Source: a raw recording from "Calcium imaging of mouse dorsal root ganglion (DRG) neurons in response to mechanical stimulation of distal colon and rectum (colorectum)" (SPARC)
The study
Colorectum, spinal nerves and T12 to S1 ganglia are removed still connected and kept in 32-34°C Krebs solution. The gut is stimulated by distension (15 and 60 mmHg), mucosal shear (20-30 ml/min) and then chemicals, while DRG neurons are imaged to find which respond and where they lie.

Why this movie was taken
It is one of many recordings, not selected for its content. It shows the T13 ganglion of a 20.1-week male mouse, saline group. The file name indicates mucosal shear (fluid flow along the gut lining); "lyr2" probably means a focal layer. VGLUT2 sensory neurons express GCaMP6f (brighter when calcium rises); only a small share serve the colon. Top: widefield fluorescence, reduced in size. Bottom: the same field aligned, showing each spot's rise over baseline relative to its surroundings (black none, white 4%), lightly smoothed; it hides field-wide changes, and movement, focus shifts or debris can light it up. Rings or crescents during shifts are probably dust. 173 frames cover 0-31.0 s, one in 18 of 3100 kept, so brief events may be missed. Stimulus onset and scale are unrecorded.

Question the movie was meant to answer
Does calcium change in any neurons of this ganglion during the shear recording, and if so, when and where?

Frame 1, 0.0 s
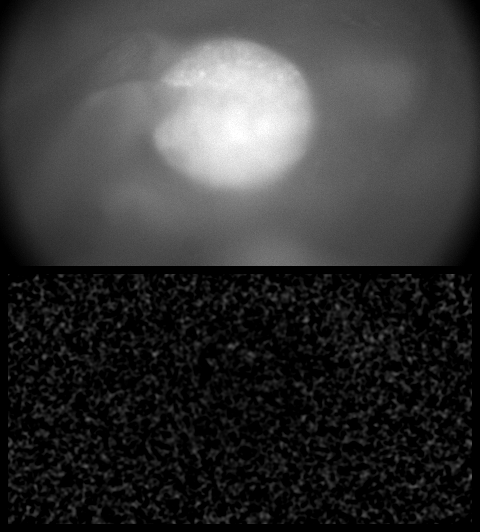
The T13 ganglion holds the cell bodies of sensory neurons whose axons split, one branch running to the periphery and one to the spinal cord. A small share of them end in the colorectal wall. There, flow along the lining should deform mucosal endings, open mechanosensitive channels and, if the depolarization is large enough, fire spikes that travel to the ganglion. In DRG neurons generally, spikes invading the soma open voltage-gated calcium channels; calcium then binds GCaMP6f, which brightens within a fraction of a second. In lumbosacral ganglia prepared this way, single spikes gave separate transients that fell to baseline within 1-2 s (PMC6513768). A shear-sensitive afferent should therefore appear as a soma-sized flash, with its neighbours silent.

At this moment most VGLUT2 neurons look to be at rest. The ganglion glows as a whole from resting GCaMP6f and probably tissue autofluorescence, but that brightness reports expression and tissue thickness as much as calcium. Small rounded profiles, probably somata, are distinguishable mainly along its upper margin; deeper cells blur together, so a response there would be harder to assign to one neuron. The rise map shows mostly noise, from which two faint, roughly soma-sized spots in the upper ganglion only just stand out. Whether flow has started is unknown, so this near-quiet is a reference state, not evidence of insensitivity.

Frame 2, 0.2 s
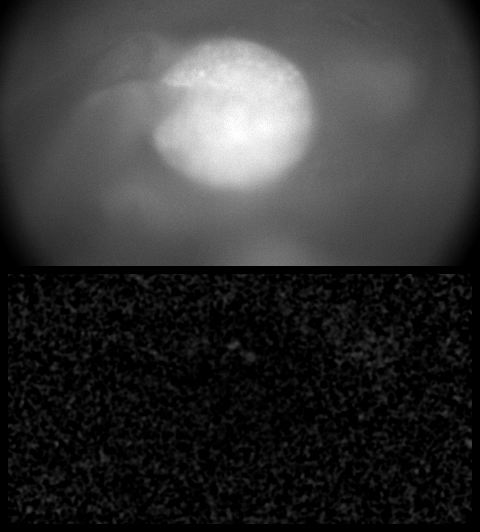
Two neighbouring neurons in the upper ganglion probably start the recording with slightly raised calcium while the rest stay quiet. Each site is roughly soma-sized, lies close to where separate somata can be made out, and stays bright as the noise drops from its level at 0.0 s, so chance speckle is unlikely.

A few spikes just before the recording would leave two somata like this, still clearing calcium. Imperfect alignment over bright, textured cells could raise such spots too, but the ganglion has not measurably moved. Because the onset was not captured, I would treat them as candidates, not responders: a calcium signal should now decay in place, each cell at its own rate. No other neuron shows a convincing rise, and the weak, diffuse patch outside the ganglion does not look like a cell.

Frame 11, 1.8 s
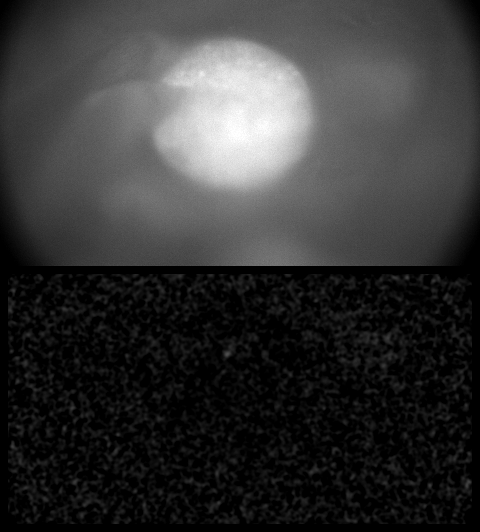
Three neighbouring neurons in the upper ganglion are probably changing calcium separately, while the others stay close to rest. Of the two sites bright at the start, one sinks into the noise by about 0.9 s and the other fades more slowly. A third site, about one soma's width from the slower one, brightens from about 0.5 s and holds a rise near 1% by 1.6 to 1.8 s.

The fading sites fit somata clearing calcium after earlier spikes, though the start of those rises was not captured. Because the slower one fades as its neighbour brightens, the pair can look like one spot sliding across the tissue, but each keeps a fixed position, as abutting somata would. The ganglion moves less than a tenth of its finest resolvable step and stays equally sharp, so tissue movement or focus change is unlikely to be the cause. A slow climb over more than a second fits several spikes adding calcium better than one. The diffuse patch outside the ganglion persists without becoming cell-like. With flow onset unknown, none of this yet speaks to shear.

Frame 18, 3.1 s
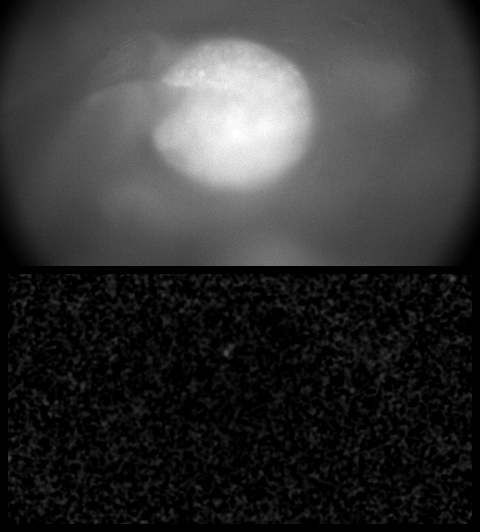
One neuron in the upper ganglion probably holds its calcium slightly raised, and a second gives a brief rise. The persistent candidate stays about 1% above baseline from 1.8 to 3.1 s without moving, which makes drifting debris unlikely. A neuron firing at a low, steady rate, or clearing calcium slowly, could hold a plateau like this. Bright texture out of register could not easily do so, because the ganglion hardly moves.

A second, soma-sized site a little further along the upper ganglion brightens from about 2.0 s, is strongest near 2.5 s and is lost in the noise by 3.1 s. A rise and fall over about a second, in place, is what a spike or two in one neuron would give. It is small, though, and has happened once, so I would count it only as a candidate. Neither site can be tied to mucosal flow.

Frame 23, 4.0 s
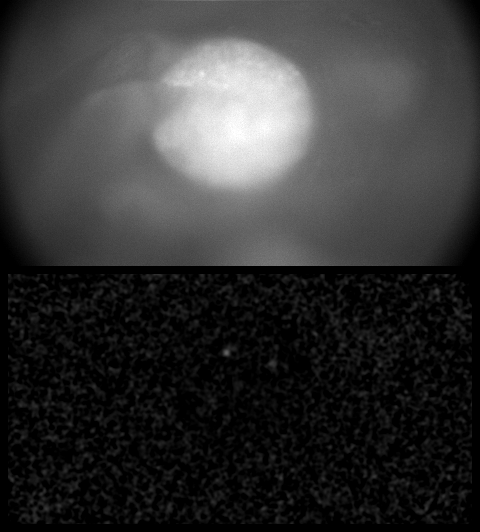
The persistent upper neuron probably gains a little more calcium, climbing from about 1.0% at 3.1 s to 1.2% at 4.0 s while most others stay near rest. Its signal sharpens from an elongated smear into a compact, soma-sized spot because the adjoining site, raised since the start, is fading beside it. One soma still loading as its neighbour recovers fits this better than debris or a bulk shift. Occasional spikes arriving slightly faster than pumps and exchangers can clear their calcium would give this slow climb; a burst should have been steeper.

At 4.0 s a second spot appears further along the upper ganglion, at the site that brightened at 2.5 s, and it stands well above the noise. A return to exactly this place makes one sporadically firing neuron more plausible than chance speckle. It still needs to decay in place, and neither site can yet be linked to flow.

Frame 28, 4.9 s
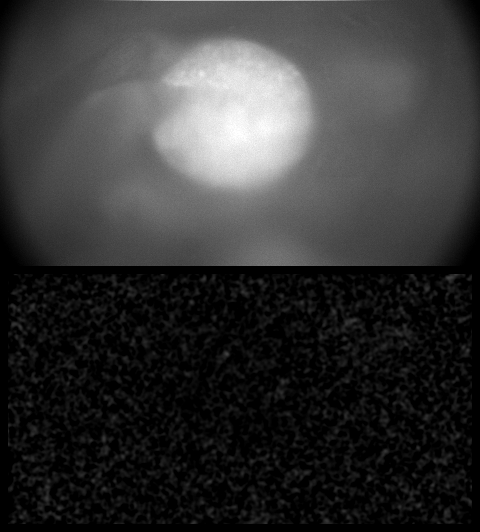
The further upper neuron has probably completed a short calcium transient, the clearest so far. Its site rises within about 0.4 s to roughly 0.9% at 4.1 s, is weaker at 4.3 s and is back in the noise by 4.7 s, all without moving. A steep rise and a decay within a second fit one spike or a very brief burst, after which the soma clears its calcium. It is the second event at this place, which favours one neuron firing now and then over noise.

The longer-lasting upper candidate holds until about 4.5 s and then falls by roughly 40% by 4.9 s, remaining visible. Slower firing, with extrusion now exceeding entry, could produce this partial decline. The two sites change at different times while the ganglion stays still and equally sharp, and the faint patch outside it slowly weakens, so a shared focus shift does not explain them. Nothing resembles a strong response or recruitment of several neurons by flow.

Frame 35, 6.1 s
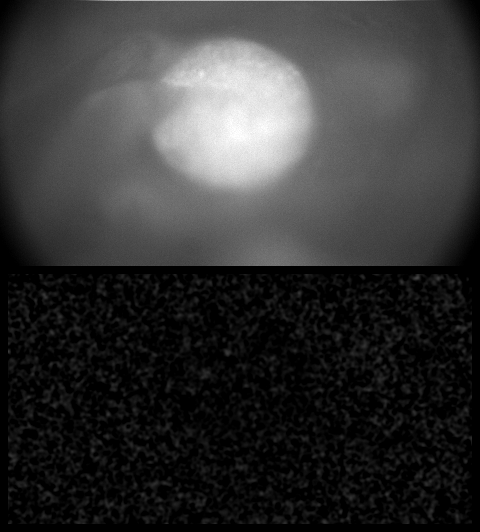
A neuron at the ganglion's cleft is probably beginning to accumulate calcium. Its site lies in the noise at 4.9 s, rises gradually from about 5.0 s and is a soma-sized spot, still weak, by 5.9 to 6.1 s. A climb this slow fits spikes that arrive a little faster than the soma can clear their calcium, rather than one burst. It lies where somata are blurred, so glow from cells above and below would dilute the change. It is not yet strong enough to call a response.

The longer-lasting upper candidate does not finish recovering: it stays at about half its earlier peak from 5.0 to 6.1 s, always in the same place. Continued sparse firing, or slow clearance, could hold that residue. The further upper site does not recur. Activity in one or two cells, with the rest quiet, gives no sign that flow is recruiting afferents together.

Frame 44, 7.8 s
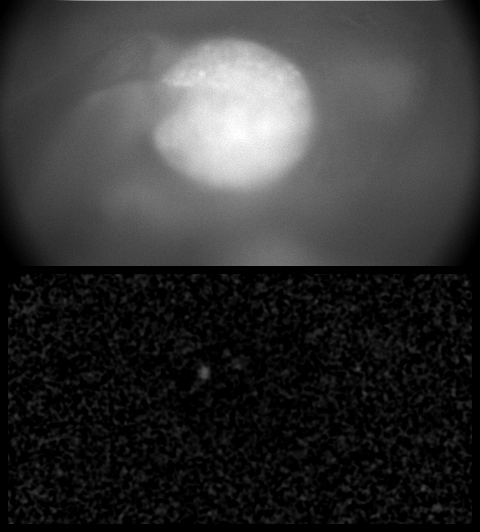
The cleft neuron is in a sustained calcium rise, the most convincing so far. Its climb pauses at about 6.1 to 6.7 s, then steepens: the spot is clear by 7.0 s and reaches roughly 1.5% by 7.8 s. Counting from its start near 5 s, the whole climb takes nearly three seconds. In this kind of preparation, spikes above about 4 Hz fuse into a smooth rise (PMC6513768), so repeated firing with calcium entry outrunning clearance is the simplest reading. Glow from blurred cells would dilute a larger change in one soma.

At 7.6 to 7.8 s a weaker, soma-sized spot appears further into the ganglion from the cleft, below the upper candidate, which stays slightly raised. A third neuron firing a spike or two could begin like this, but it needs to decay in place. The ganglion neither moves nor loses sharpness, which argues against a focus shift. A lone, strongly active cell fits a sparse colonic afferent, but spontaneous firing would look the same.

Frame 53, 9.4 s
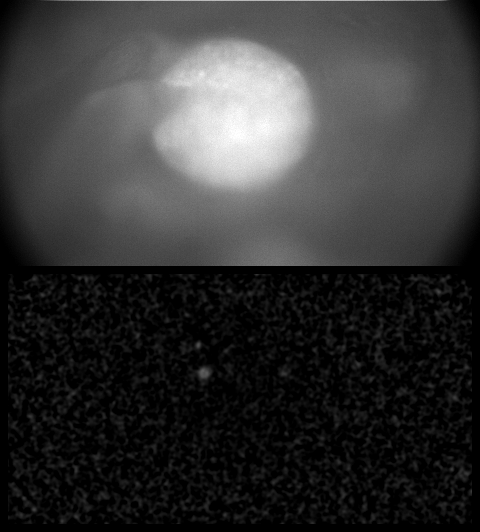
The cleft neuron passes its calcium peak and begins a slow decline. Its site reaches about 1.9% at 8.3 s, then dims by roughly a fifth by 9.4 s, compact and in place. In this preparation GCaMP6f usually recovered within 1-2 s of firing (PMC6513768), so a fall this gradual suggests that spikes continue at a lower rate, though slow clearance from the soma could also contribute. Its fixed position and the ganglion's unchanged sharpness make noise or a focus step unlikely.

The weaker spot further into the ganglion fades from 7.9 s and is lost by about 8.6 s. A short rise and fall while the cleft neuron stays bright fits a separate neuron firing briefly. A small spot by the bright somata of the upper lip persists weakly from 8.1 s and strengthens at 9.4 s, when a fainter one shows on the far side. These could be more neurons starting to fire, but both are small. A sustained shear afferent or spontaneous firing would look alike at the cleft.

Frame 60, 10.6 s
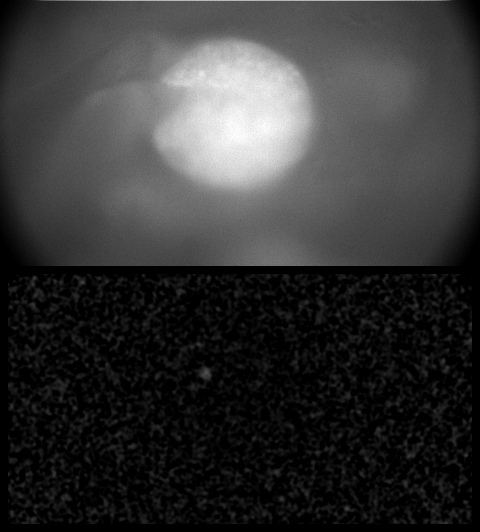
The cleft neuron keeps recovering slowly, clearing calcium somewhat faster than new spikes bring it in. Its site stays compact and in place from 9.4 to 10.6 s while falling to about 60% of its peak. A decline this gradual, more than two seconds after the peak, fits firing that slows rather than stops.

A neuron by the bright somata of the upper lip probably fires briefly over the same interval. Its spot peaks at about 9.7 s, near 0.9%, halves by 10.1 s and leaves only a faint trace at 10.4 s. A fainter, less fixed patch on the ganglion's far side fades between about 9.5 and 10.1 s and is too weak to assign to a cell. The ganglion does not move or change sharpness as they fade, so separate recovery of two sources is more likely than a shared tissue shift. No group of neurons joins the cleft cell, and a link to flow remains untested.

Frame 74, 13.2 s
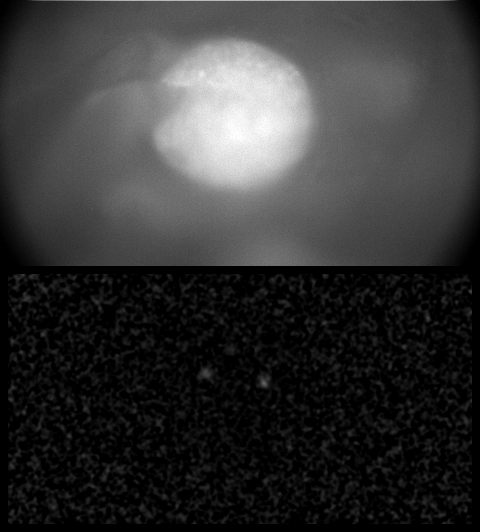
A second strong transient begins, in a neuron deeper in the middle of the ganglion. Its site is in the noise at 12.6 s, visible at 12.8 s and brightest at 13.2 s, as a compact, soma-sized spot near 1%. A rise from nothing in about half a second fits a spike or brief burst opening calcium channels in the soma, and is far faster than the cleft neuron's climb. Decay in place would complete the case.

Other neurons are also active before it. The upper candidate brightens again from about 11.3 s, close to 1%, and is still weakly raised at 13.0 s, while the further upper site gives a third brief rise at 12.4 to 12.8 s. The cleft neuron stops declining at a little over half its peak and holds there, as continued slower firing would allow. The ganglion stays still and equally sharp, so a focus change is unlikely. Staggered onsets in four cells do not suggest synchronous recruitment, but different thresholds and spontaneous firing both remain possible.

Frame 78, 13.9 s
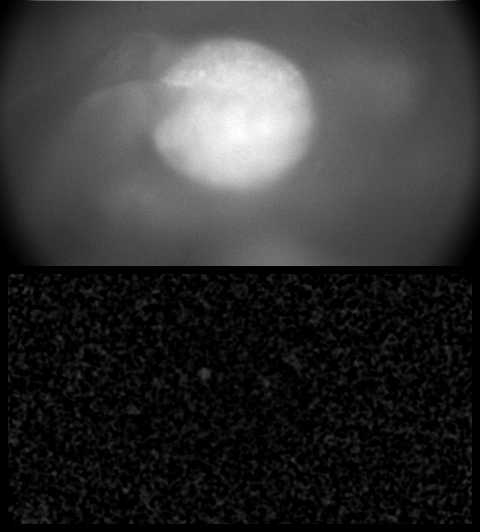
The mid-ganglion neuron is recovering from a short calcium transient. Its site is brightest at 13.2 s, falls to a little over half by 13.5 s and is still clearly raised at 13.9 s, all without moving. An abrupt rise followed by a slower decline in place is what a single spike or very brief burst would give: calcium entry stops with the firing, then buffers, pumps and exchangers clear calcium from the soma and GCaMP6f dims. In this preparation elsewhere, recovery took 1-2 s (PMC6513768), which fits the lingering tail. The shape makes a one-frame artefact very unlikely.

The cleft neuron strengthens slightly to about 13.7 s and dims a little at 13.9 s, while its neighbour fades steadily. A focus change shared by both sites would not easily explain these separate time courses. The two are therefore probably firing differently, one sustained and one briefly. No other soma clearly joins them, and neither pattern can be tied to flow without a known onset.

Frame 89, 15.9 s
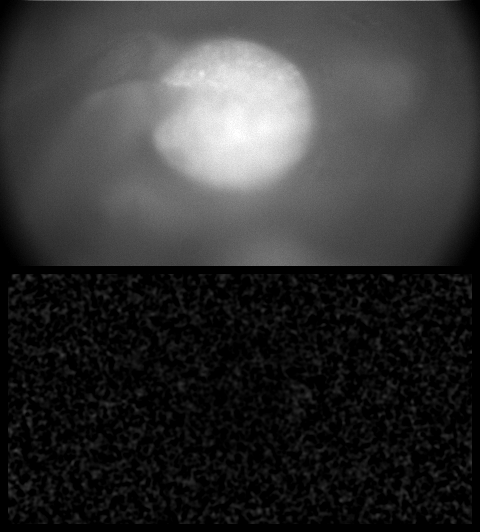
The cleft neuron probably slows or stops firing after about ten seconds of raised calcium. Its site holds near half its peak until about 15.0 s, then falls by 15.5 s to roughly a fifth, where it stays faintly visible in place. Pumps and exchangers clearing a load that spikes no longer replace would give this decay, and the remainder suggests that recovery is not quite complete. The mid-ganglion neuron has already faded by about 14.6 s.

The neuron further into the ganglion fires again: a soma-sized spot appears at 14.6 to 14.9 s, near 0.8%, and is fading by 15.1 s. It lies at the place that brightened near 7.7 s, and the event has the same brief shape, so one cell firing a spike or two at long intervals is a good reading. It fades before the cleft site has finished falling, and the ganglion stays equally sharp, so a return to an earlier focus does not explain both. A broad far-side patch emerging from about 15.3 s is too diffuse to assign to one soma. No neurons are being recruited as a group.

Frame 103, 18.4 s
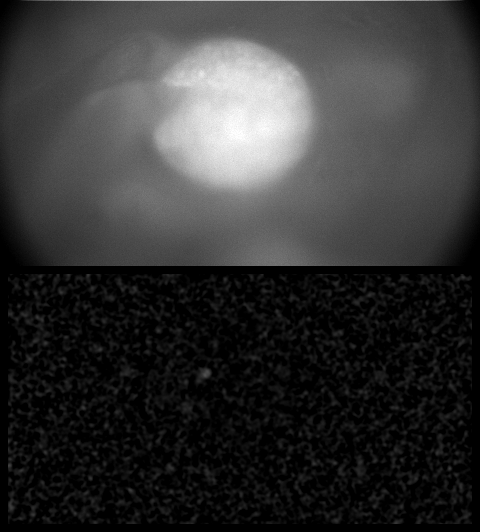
The cleft neuron enters a second calcium rise before it has fully recovered from the first. Its site stays faintly raised through 17.1 s, climbs from about 17.3 s, is clear at 17.8 s and reaches about 60% of its earlier peak by 18.4 s, at the same place. Spikes arriving faster than the soma can extrude calcium would give this climb of about a second, quicker than the first. Firing in bouts could reflect either an irregular spontaneous discharge or repeated mechanical drive.

The far-side patch strengthens to about 16.4 s and fades by 18.0 s. It is broader and weaker than the other sites, as a neuron deep in the ganglion would look through scattering tissue, but it could also be a mixture of cells or background. It fades as the cleft site brightens, yet the ganglion's surface stays equally sharp and in place, so a focus drift swapping one for the other is unlikely. A faint smudge across the cleft, in the lower lobe, is only just appearing at 18.2 to 18.4 s.

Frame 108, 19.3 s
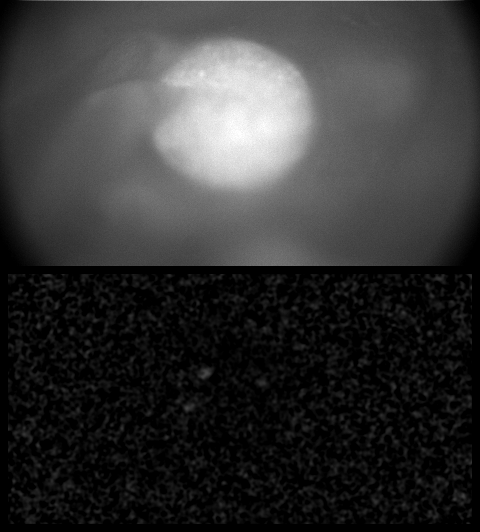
The cleft neuron keeps its calcium raised, and two other neurons probably join it. The cleft site peaks near 18.5 s, dips by about a quarter around 19.1 s and recovers by 19.3 s. A short pause in firing would let extrusion briefly win, then lose again, though a dip this small is close to the noise.

Across the cleft, in the lower lobe, a second site builds steadily from a smudge to a soma-sized spot by 19.3 s, a slow climb like the cleft neuron's own. In mid-ganglion a third brightens at 19.1 to 19.3 s, at the place that flashed at 13.2 s and about half as strongly, so it is probably that neuron firing again. The ganglion neither shifts nor softens, which makes a focus drift raising all three unlikely. Staggered onsets could reflect afferents with different thresholds answering one stimulus, or unrelated firing. Three cells active together is the most seen so far, but it is not evidence of recruitment by flow.

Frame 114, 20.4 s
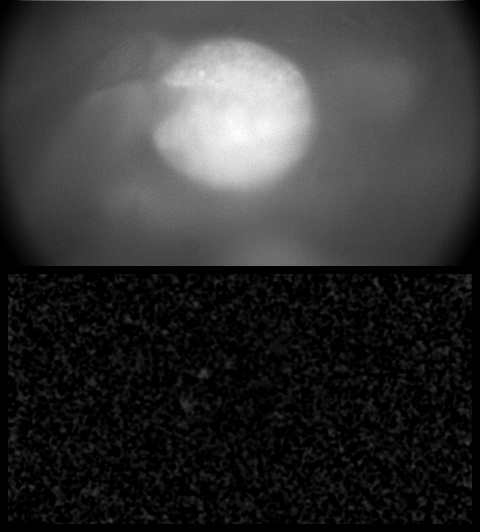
The neurons on either side of the ganglion's cleft both stay active and only begin to dim. The lower-lobe site strengthens to about 0.9% near 19.8 s and loses perhaps a fifth by 20.4 s. The cleft site holds until about 20.0 s and is down by a similar fraction at 20.2 to 20.4 s. Neither moves, and both remain well above the noise, so their firing has probably slowed rather than stopped.

The mid-ganglion neuron stays weakly raised until about 19.8 s and fades by 20.2 s, while its two neighbours are still bright. A spike or two, as at 13.2 s, would give that shorter event. The cleft and lower-lobe cells could share one drive that is weakening, or simply overlap by chance. The ganglion's sharpness does not change as they dim, so focus drift is a weak alternative. No wider recruitment by flow is visible.

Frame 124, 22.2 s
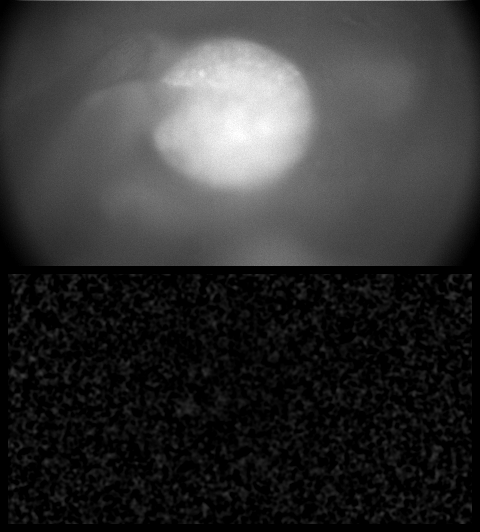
The neurons on either side of the ganglion's cleft probably slow their firing at different times. The lower-lobe site brightens again to its strongest level, just under 1%, at about 20.9 to 21.1 s, while the cleft site recovers only slightly at 20.7 s and then falls to a faint trace by 21.3 s. The lower-lobe site stays compact until about 21.6 s and is a weak, diffuse smudge by 22.0 to 22.2 s. Two somata with separate spike trains would diverge like this, each clearing its calcium once firing slows. A few extra spikes would account for the lower-lobe rebound.

The ganglion keeps its position and sharpness throughout, and one site rises as the other falls, which a simple focus drift would not give. Both sites leave a faint residue at 22.2 s, so neither has fully recovered. No other soma clearly joins. The ganglion shows sparse activity, still not attributable to flow.

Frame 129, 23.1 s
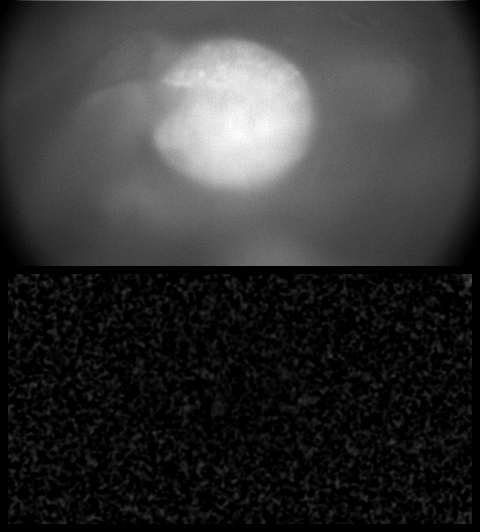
The two neurons beside the cleft have nearly recovered, but neither is quite at rest. From 22.3 to 23.1 s the lower-lobe site lingers as a faint smudge and the cleft site is fainter still, both in place and only a little above the noise. A slow last stage of calcium clearance, or a few sparse spikes, would leave a residue like this. If these signals are calcium, pumps and exchangers are now bringing both somata back toward their resting level.

A weak smudge in the lower middle of the ganglion and a patch at its far margin, visible at 23.1 s, are barely above the noise and too diffuse to assign to neurons. The ganglion's sharpness does not change measurably, so there is no need to invoke a focus shift; noise or unresolved deep cells would do. No soma is newly and convincingly active, and there is no sign of recruitment by flow.

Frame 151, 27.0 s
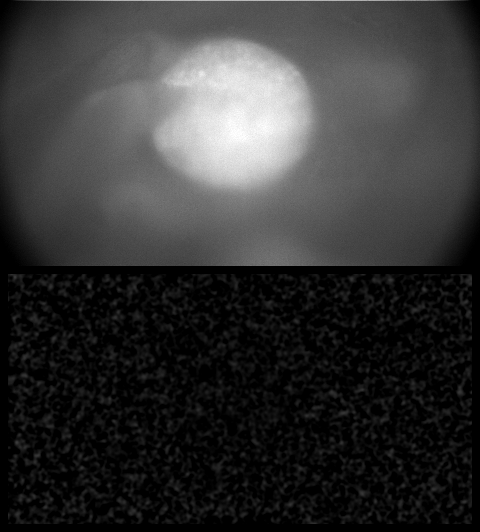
One neuron inward from the cleft fires again as the rest of the ganglion settles. A soma-sized spot in the upper middle begins to rise at 26.1 s, peaks near 0.8% at about 26.5 s and is almost back in the noise by 27.0 s. It is the third such event at this place, after those near 7.8 and 14.8 s, with a much weaker rise there or close by at about 24 s. Each lasts about a second or less, so one neuron firing a spike or two at long intervals is the simplest reading. Events so far apart, with no known flow timing, could be spontaneous or driven.

The cleft and lower-lobe neurons finally return to rest, the first by about 24.0 s and the second by about 24.5 s, and show no renewed bout. If flow continues, adaptation of mechanosensitive endings could produce this silence; if it has ended or never drove these cells, simple rest would do so too. The far-margin patch is gone, and no group of afferents is recruited.

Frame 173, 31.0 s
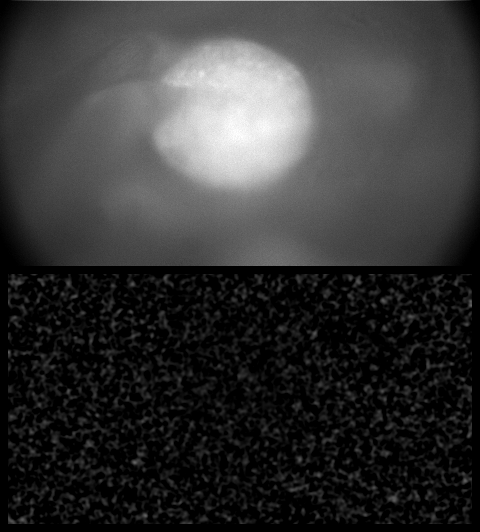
The ganglion's neurons end the recording near rest. No soma shows a new calcium rise from 27.0 to 31.0 s, and both sites beside the cleft stay silent, as they have for more than six seconds. At 31.0 s the speckle strengthens inside and outside the ganglion alike, with its brightest specks beyond the margin. That is noise, probably from less smoothing at the end of the recording, as at 0.0 s, rather than a shared calcium rise.

Over the whole movie, the best candidates are the cleft neuron (about 5 to 15.5 s and again 17.3 to 24 s), the mid-ganglion neuron (13.2 s, weaker at 19.3 s), the inner neuron (brief events near 7.8, 14.8 and 26.5 s), the upper neuron (0.5 to about 8 s and 11.3 to 13 s), the further upper neuron (2.5, 4.1 and 12.6 s) and the lower-lobe neuron (about 18 to 24 s). Rises of about 1-2%, each fixed in place with its own time course while the ganglion stays still and sharp, fit sparse firing better than focus change. Without a known flow onset or a repeated stimulus, shear responses and spontaneous firing cannot be separated, and the silent cells cannot be called insensitive.

